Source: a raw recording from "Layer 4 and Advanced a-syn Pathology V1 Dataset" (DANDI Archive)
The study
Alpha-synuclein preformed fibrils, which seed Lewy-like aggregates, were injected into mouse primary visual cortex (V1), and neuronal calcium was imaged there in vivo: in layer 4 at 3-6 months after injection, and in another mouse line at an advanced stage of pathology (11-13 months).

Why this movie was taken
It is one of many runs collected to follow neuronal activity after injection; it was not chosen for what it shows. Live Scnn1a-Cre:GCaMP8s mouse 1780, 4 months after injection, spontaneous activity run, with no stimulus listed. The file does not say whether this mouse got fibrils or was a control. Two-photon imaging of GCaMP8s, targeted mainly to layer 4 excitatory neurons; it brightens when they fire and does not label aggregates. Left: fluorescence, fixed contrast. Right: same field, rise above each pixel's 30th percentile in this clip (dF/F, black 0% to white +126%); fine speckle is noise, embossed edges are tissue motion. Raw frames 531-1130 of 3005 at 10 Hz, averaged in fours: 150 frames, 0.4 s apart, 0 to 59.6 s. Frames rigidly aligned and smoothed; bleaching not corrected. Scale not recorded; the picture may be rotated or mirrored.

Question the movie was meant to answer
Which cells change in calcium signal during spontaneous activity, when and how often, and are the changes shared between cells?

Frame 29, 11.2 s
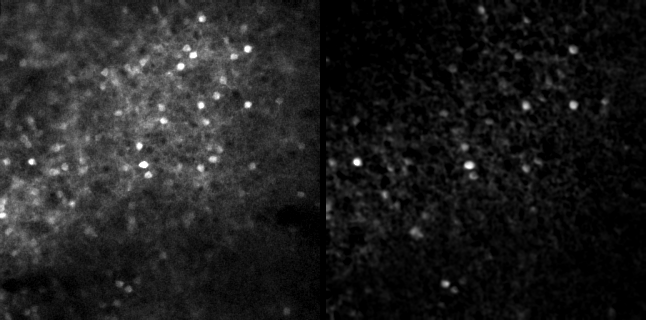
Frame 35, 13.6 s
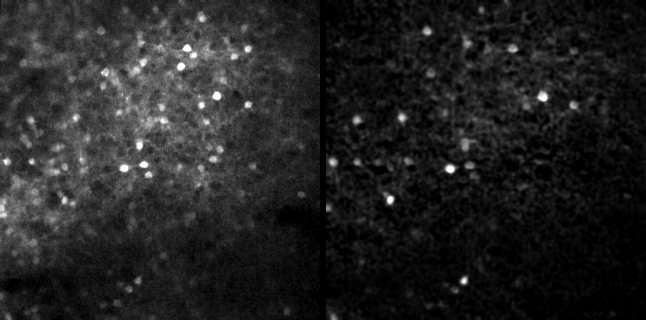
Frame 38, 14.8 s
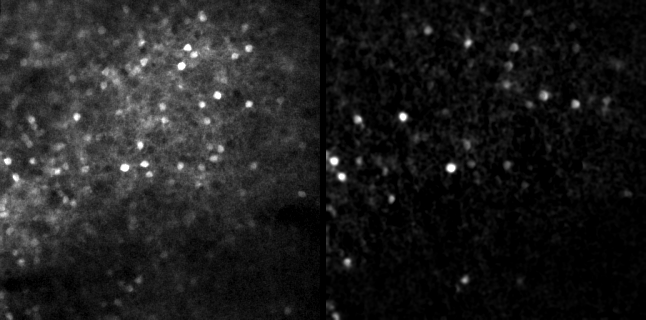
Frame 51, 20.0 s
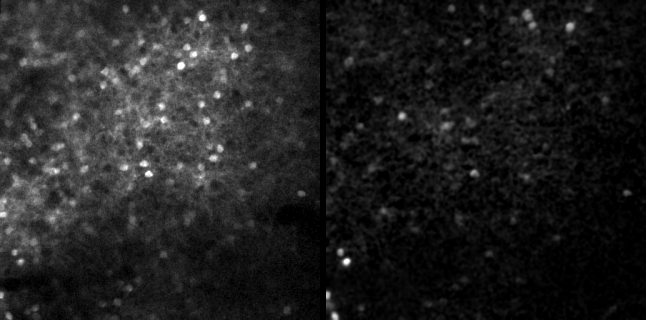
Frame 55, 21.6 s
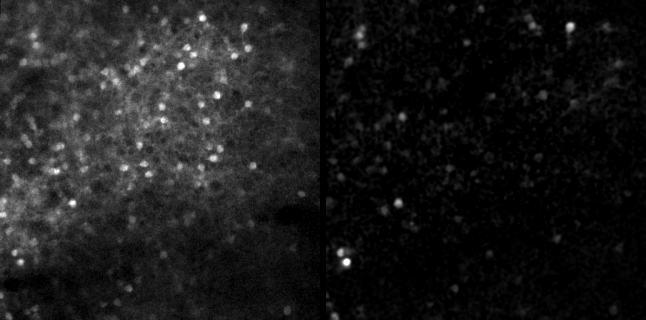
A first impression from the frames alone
Two neighbouring layer 4 neurons take turns in the same order twice, then hand back. Seen: B bursts at 9.6-11.2 s, then A holds a plateau at 13.2-16.8 s while B is only modestly raised. About 30 s later the order repeats: B is strong around 45.6-47.6 s with A weak, both are raised at 48.4 s, A holds 49.2-56.0 s while B sinks, and by 57.6 s B is the brighter again. The notes treat these as separate bursts and do not mention the repeated B-then-A order. Inference: this could be a fixed short sequence, or competition through shared inhibitory interneurons in which one cell dominates until it adapts. Two repeats picked by eye among about 120 cells may be chance, and the plane changed between them.

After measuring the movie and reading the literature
Two neighbouring neurons' repeated order fits chance
Two neighbouring mouse visual-cortex neurons became strongly active in the same order twice in a minute, but they overlapped at each handover, and one such neighbour pair in this field is about what chance gives, although one minute is too short to rule out a real link.

The decisive test could not be run: only one minute of the recording, 600 of 3005 raw frames, was available, and the two cells could not be found in this mouse's other movies. The conclusion is limited to one pair in one clip.

Seen. A and B are separate somata 20 px apart that stay in place. In 2 of 2 A plateaus, B's plateau starts 3.6 s earlier (9.2 then 12.8 s; 44.8 then 48.4 s), and B is brighter again by about 57.6 s. The order survives all 8 thresholds and corrections tried. The correlation peaks with B leading by 4.4 s, r = 0.84, with similar lags in both halves.

Also seen, against the first reading. The second episode begins with both cells: A crosses 25% at 44.0 s, B at 44.4 s. The plateaus overlap at 3 of 3 handovers, and B is at 27-65% dF/F through A's first plateau. Strict exclusion is therefore not there. Above 60-90% the cells are together less than expected, but not significantly, so partial turn-taking at high activity is neither shown nor excluded. Anticorrelated neighbour pairs are not in excess in any of 6 movies.

Is the order more than chance? 1 neighbour ordered pair qualifies against 0.46 expected, P = 0.40; at any distance 8 against 9.2. A-B ranks first of 380 ordered neighbour pairs by lead correlation, but shifted data do as well in 51% of runs, and 13 of 6,320 pairs at all distances match it. Four of 5 other movies are at null level.

Evidence against my reading. At the strictest threshold 0.15 such pairs are expected, P = 0.15; neighbours as a class show excess lagged correlation (13 against 6.5, P < 0.01); one gratings run has 5 repeats against 1.5, P = 0.018 uncorrected; the pair's own shift p is 0.027 before selection. Power is low: an exact planted delay reached only p = 0.08.

Processing. Rigid alignment and four-frame averaging cannot create a 3.6 s order, but they hide order below 0.4 s. Display clipping flattens A's tops; clipping harder leaves the lag at 4.8 s, r = 0.79. The 30th-percentile baseline sets amplitudes, not onset order (inference). The short excerpt is the real hazard: it holds two episodes.

Untested: cause and mechanism. The nearest opened paper reports visual-cortex sequences over about 1 s; nothing new is established here.

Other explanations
(1) Loose fixed B-to-A sequence: about 8%. For: equal 3.6 s gaps in 2 of 2 plateau starts, lags 4.0 and 4.8 s in the halves, order kept at 8 of 8 settings. Against: A and B rise together at 44.0-44.8 s; A's 30.8 s event has no B before it. A 3.6 s gap is far longer than a synaptic delay (established knowledge).

(2) Competition through shared inhibition: about 2%; mechanism untested, no inhibitory cell is labelled. Against: overlap at 3 of 3 handovers; anticorrelated (<-0.2) neighbour pairs not in excess in any of 6 movies (this one 37 of 190, null 47.0 [36-57]). For: fewer joint frames than expected above 60-90%, not significant.

(3) Shared slow drive (arousal, movement) with different delays as the main cause: about 8%. For: excess of lagged correlation among neighbours. Against: A-population r 0.30, B-population r 0.06; partial A-B r 0.18. Behaviour is not recorded in what was available.

(4) Plane change, cross-talk, splicing: below 2%.

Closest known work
Nearest opened: PMC8376248 (passages): layer 2/3 visual cortex, spontaneous activity, ensembles, with a supplementary seqNMF analysis of temporal sequences in windows of about 1 s that persist across days. Same: repeated order of firing in visual cortex. Differs: multi-cell, much longer data, shorter lags, other layer. Left as new: nothing established; only an untested two-cell, 3.6 s order.

PMC8643497 (opened in passages): fibril-seeded mice, layer 2/3 somatosensory cortex; pairwise zero-lag correlations against circularly shifted data, unchanged when stationary, raised during whisking. No lagged pair order in the passages read.

PMC7604497 (opened in passages): theory of feature-specific suppression between V1 excitatory cells, citing Chettih and Harvey 2019 (PMC6682407, tried, not in the open collection). Perturbation, not spontaneous alternation.

PMC3689151 (opening of abstract only): repeating spike sequences in CA3 ex vivo at millisecond precision.

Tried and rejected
NOT RUN: the decisive test (all 3005 frames at 10 Hz) because only 600 raw frames, averaged in fours, were available; stimulation of one cell while recording the other; matching A and B in the same mouse's other movies, which failed.

Looser motif count (partner onset 1.2-6 s before, twice): 27 neighbour pairs, null 30.1 [22-39]; all 556, null 511.2 [468-562]. Lead/lag asymmetry of A-B: p = 0.047 dF/F, 0.154 neuropil-corrected: not robust. "Neighbours are independent" was rejected: lagged correlations above 0.7 are in excess among them, and lag-correlated pairs also exceed the null in the other movies. The comparison of joint activity with expectation below 50% was first read as evidence of positive coupling; it is not significant, so it is used only against strict exclusion.

